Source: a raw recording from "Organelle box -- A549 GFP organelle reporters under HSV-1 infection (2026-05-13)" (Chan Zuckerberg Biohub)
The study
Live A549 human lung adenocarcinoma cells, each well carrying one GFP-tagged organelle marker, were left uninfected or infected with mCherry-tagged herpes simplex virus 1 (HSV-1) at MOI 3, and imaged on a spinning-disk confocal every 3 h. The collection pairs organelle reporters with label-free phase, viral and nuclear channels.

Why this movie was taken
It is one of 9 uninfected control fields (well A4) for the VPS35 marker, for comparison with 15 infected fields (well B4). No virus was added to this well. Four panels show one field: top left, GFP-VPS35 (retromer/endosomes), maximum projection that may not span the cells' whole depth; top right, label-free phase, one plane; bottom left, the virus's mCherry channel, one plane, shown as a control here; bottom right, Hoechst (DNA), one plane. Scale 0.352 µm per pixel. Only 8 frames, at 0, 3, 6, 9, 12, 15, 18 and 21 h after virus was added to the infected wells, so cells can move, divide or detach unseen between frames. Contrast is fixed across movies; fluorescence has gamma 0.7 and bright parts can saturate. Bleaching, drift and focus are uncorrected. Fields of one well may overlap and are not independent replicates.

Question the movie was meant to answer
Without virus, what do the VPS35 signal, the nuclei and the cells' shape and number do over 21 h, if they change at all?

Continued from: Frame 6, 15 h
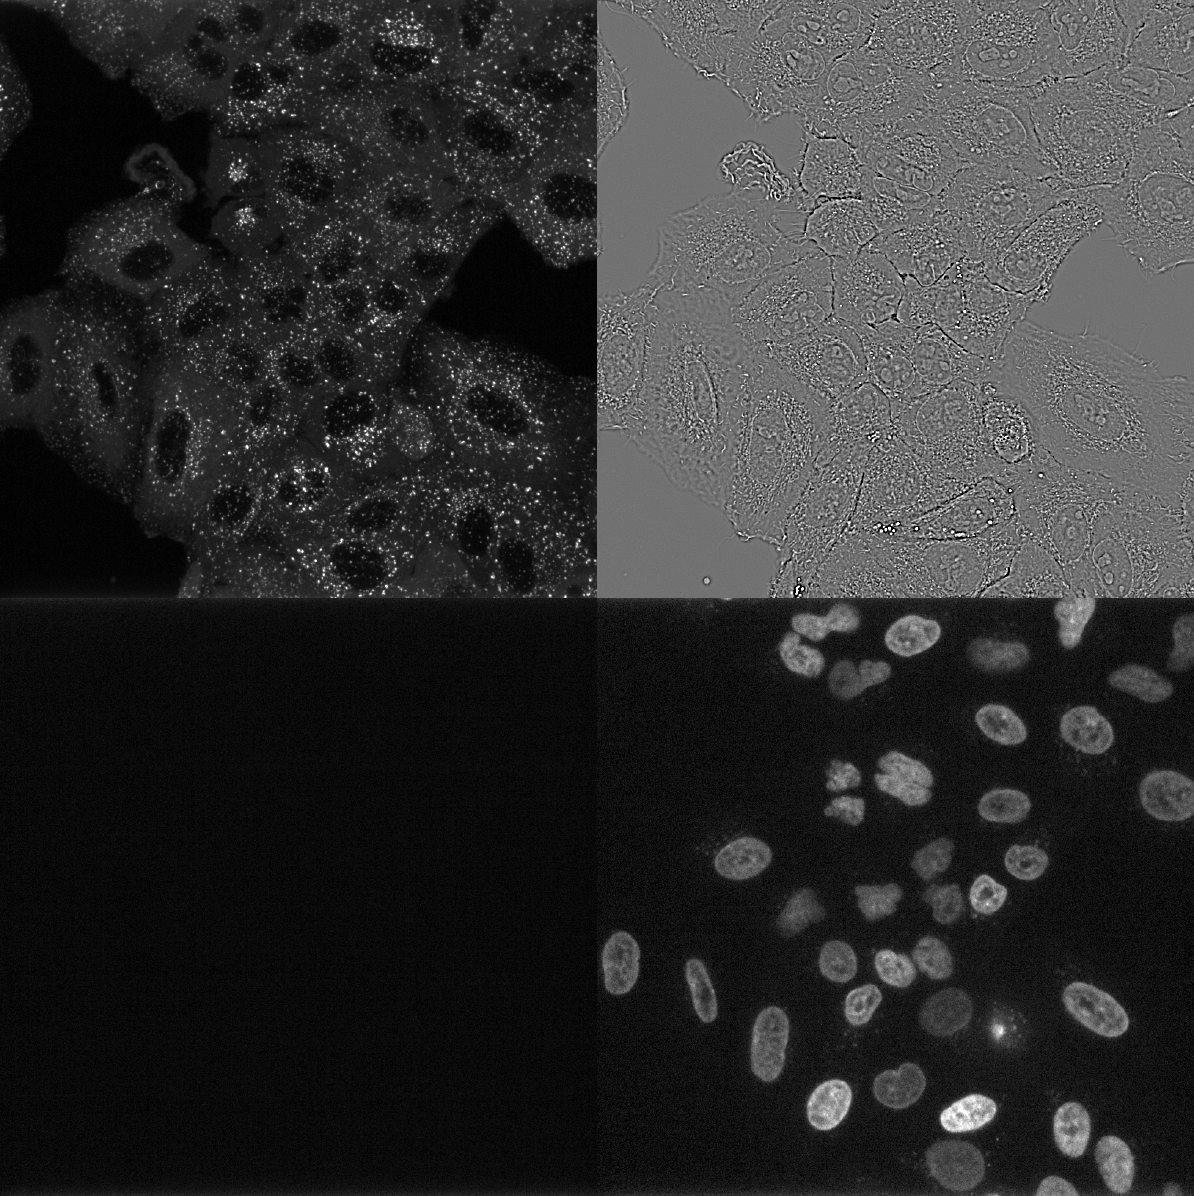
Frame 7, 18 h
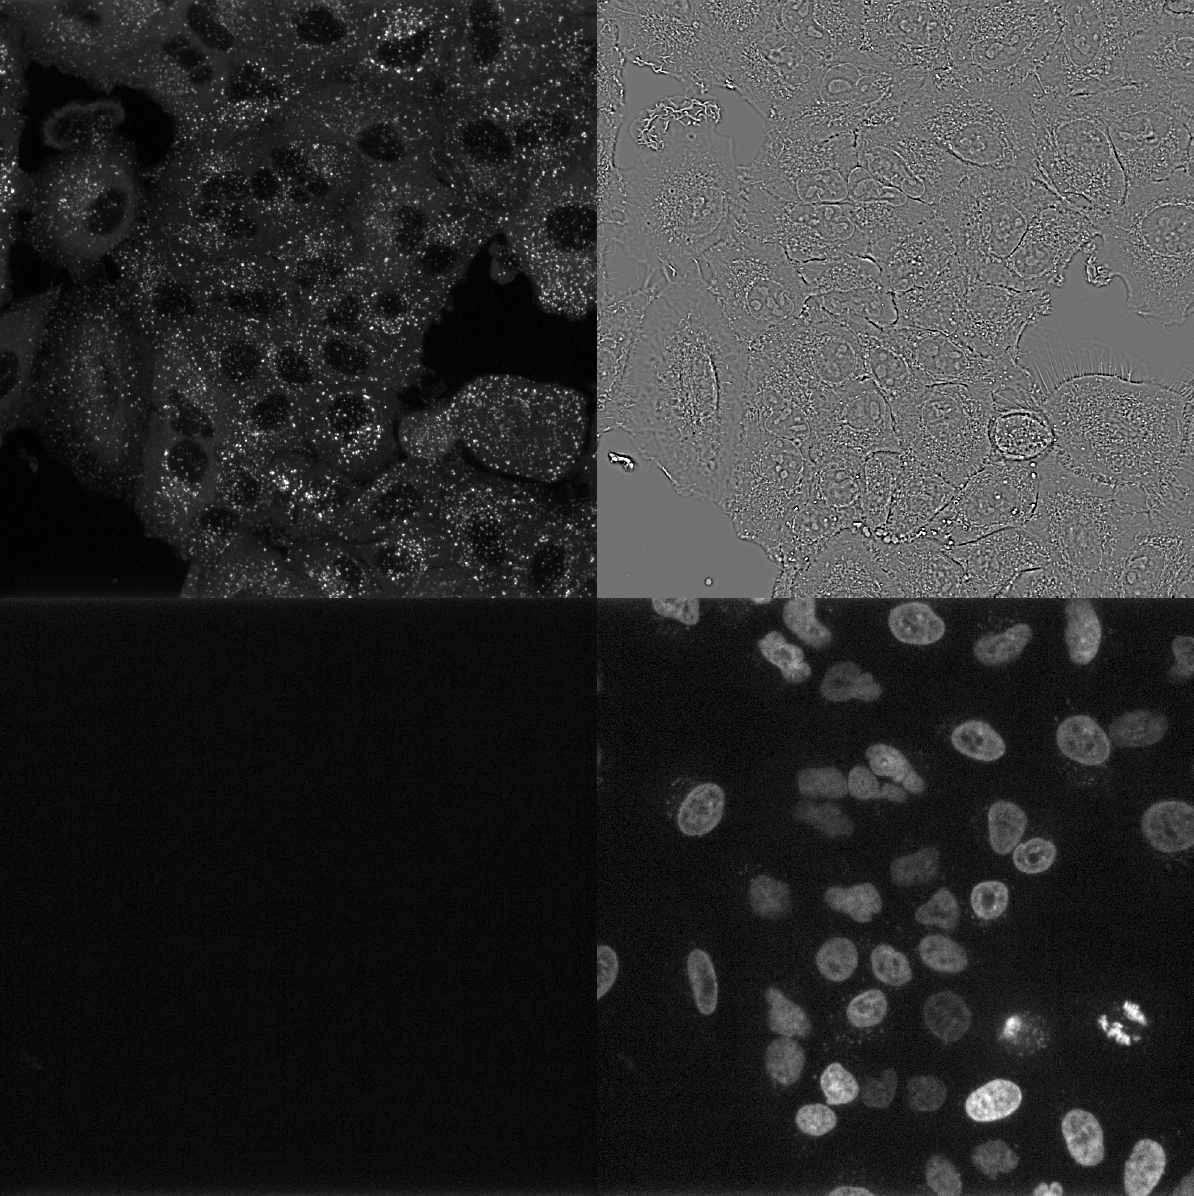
The epithelium is dividing actively. The large spread cell at right has entered mitosis: its oval nucleus is now bright chromosome clumps, and its lamella has retracted, leaving retraction fibres across the bare substrate. This is probably prometaphase, though the scattered clumps could be a misaligned or multipolar division. Discrete VPS35 puncta still fill the cell, so the diffuse pattern at 3 h is not obligatory in mitosis.

Two interphase nuclei toward the lower left have each become a close pair, most likely by division. The kidney-shaped nucleus beside them has probably divided too, as has the large dim nucleus at the lower edge, now two smaller ones. The crumpled daughters of 15 h have enlarged and smoothed, and their tight VPS35 clusters have dispersed within 3 h. The daughters of the 0 h metaphase cell, by contrast, still keep theirs, so how long endosomes stay gathered differs between cells.

The deeply cleft body is now separate, lobed nuclei with an apparent cell border between them, so failed cytokinesis is unlikely. The wrinkled fold has moved with its cell, still at its leading edge, which favours a folded lamella.

The granular cell persists, rounded, with a bright chromatin body and diffuse VPS35; mCherry remains empty.

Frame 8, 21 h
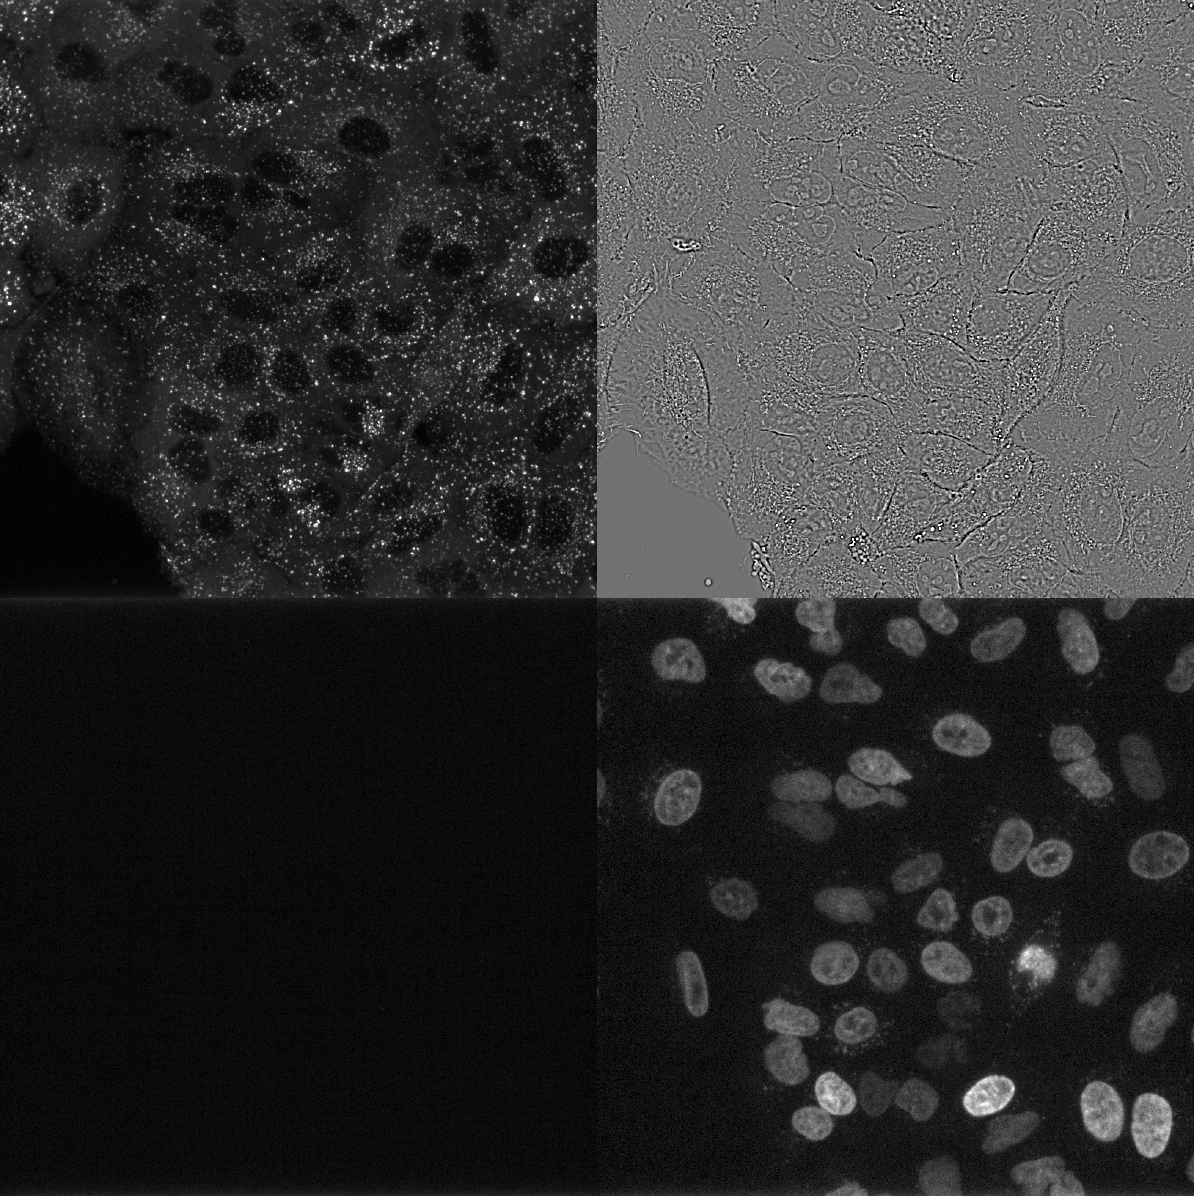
The epithelium has closed most of its remaining gaps by dividing and respreading. The large mitotic cell at right has produced two well-separated interphase nuclei in flattened cells that, with their neighbours, cover the formerly bare substrate; this argues against a failed or grossly multipolar division. Three other large nuclei (top, upper right and lower centre) have been replaced by smaller pairs, most likely by mitosis. The dim lower-centre daughters each have a tight VPS35 cluster beside them, but their mother had a dense cluster in every earlier frame, so this may be a trait the daughters inherit rather than a sign of recent division. The upper-right pair lacks obvious clusters.

The granular cell now appears stretched into a granular spindle whose lower tail reaches its former position, with a larger, still bright nucleus, Hoechst specks around it and discrete VPS35 puncta. It is most likely the same cell, which makes pyknosis and death improbable; stress with reversible rounding fits better.

The wrinkled lamella is gone as the upper-left gap sealed, so its cell has probably flattened it out. Over 21 h, growth and shape changed, while VPS35 kept its mixed punctate and cytosolic pattern, about a fifth dimmer per covered area than at 0 h; mCherry stayed empty.

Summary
Uninfected A549 cells grow as an epithelium, dividing and spreading into free space while retromer stays distributed between endosomes and cytosol. At 0 h, separate islands held about 28 nuclei in view, including a probable metaphase. Probable mitoses followed at 3, 12, 15, 18 and 21 h, often seen only as one large nucleus replaced by two small ones. Cells rounded, condensed their chromatin, then flattened and rebuilt interphase nuclei: the mid-island mitosis of 3 h had resolved by 6 h, and that of the large right-hand cell at 18 h had resolved by 21 h. Lamellae almost sealed the lower cleft by 9 h; cell cover rose from about 61% to 95% of the field, leaving bare substrate mainly at the lower left by 21 h, with about 50 nuclei in view. GFP-VPS35 stayed in scattered puncta over cytosolic haze. Local variations were a finer, more diffuse pattern in one mitotic cell (3 h), a perinuclear bias in a spread cell (6 h), and tight juxtanuclear clusters, lasting under 3 h in one daughter pair but from 3 to 21 h in another, and present throughout in some interphase cells.

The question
Largely answered for this field. Without virus, nuclear number nearly doubled (0 versus 21 h, rough counts), through division plus an unknown contribution from migration. Cells became more crowded and closed their gaps; most nuclei stayed smooth ovals, with small, lobed or crumpled forms often following division. VPS35 kept its punctate and cytosolic pattern in every frame, with no change in apparent punctum size and about 8% fewer puncta per cell-covered area. Its mean signal per covered area fell gradually by about 20%, and equally in a second field of the same well; bleaching, focus or projection could cause this, so steady abundance is unproven. mCherry stayed empty throughout. Three-hour gaps limit fate calls, and fields of one well are not independent replicates.

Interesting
1. Juxtanuclear VPS35 clustering looks partly like a cell-specific trait. The 0 h metaphase cell's daughters were clustered from 3 to 21 h; a lower-centre cell was clustered from 0 to 18 h and so were its daughters at 21 h; yet the 15 h pair lost its clusters by 18 h and other daughters never showed them. Inherited microtubule or endosome organization could combine with brief centrosomal gathering after cytokinesis. Moderately sure. Test with 5-min imaging over two generations, a centrosome marker, and dynein inhibition.

2. Several nuclei were lobed or crumpled: daughters at 15 h smoothed by 18 h, while one daughter of the 0 h metaphase cell stayed lobed from 3 to 18 h beside a smoother sister. The first suggests normal nuclear re-expansion, the second a segregation or lamina defect. Sure of the shapes, unsure of cause. Test with H2B and lamin reporters in z-stacks.

3. A granular cell compacted from 9 to 18 h with a small bright chromatin body, then a granular spindle-shaped cell, its tail at the same spot, stood there at 21 h with a larger nucleus and the same Hoechst specks. Reversible rounding under stress fits best; replacement by another cell is less likely but not excluded. Moderate to low confidence. Test with faster tracking and caspase and membrane-integrity dyes; DNA and lysosome markers would identify the specks, and a mycoplasma test is sensible.

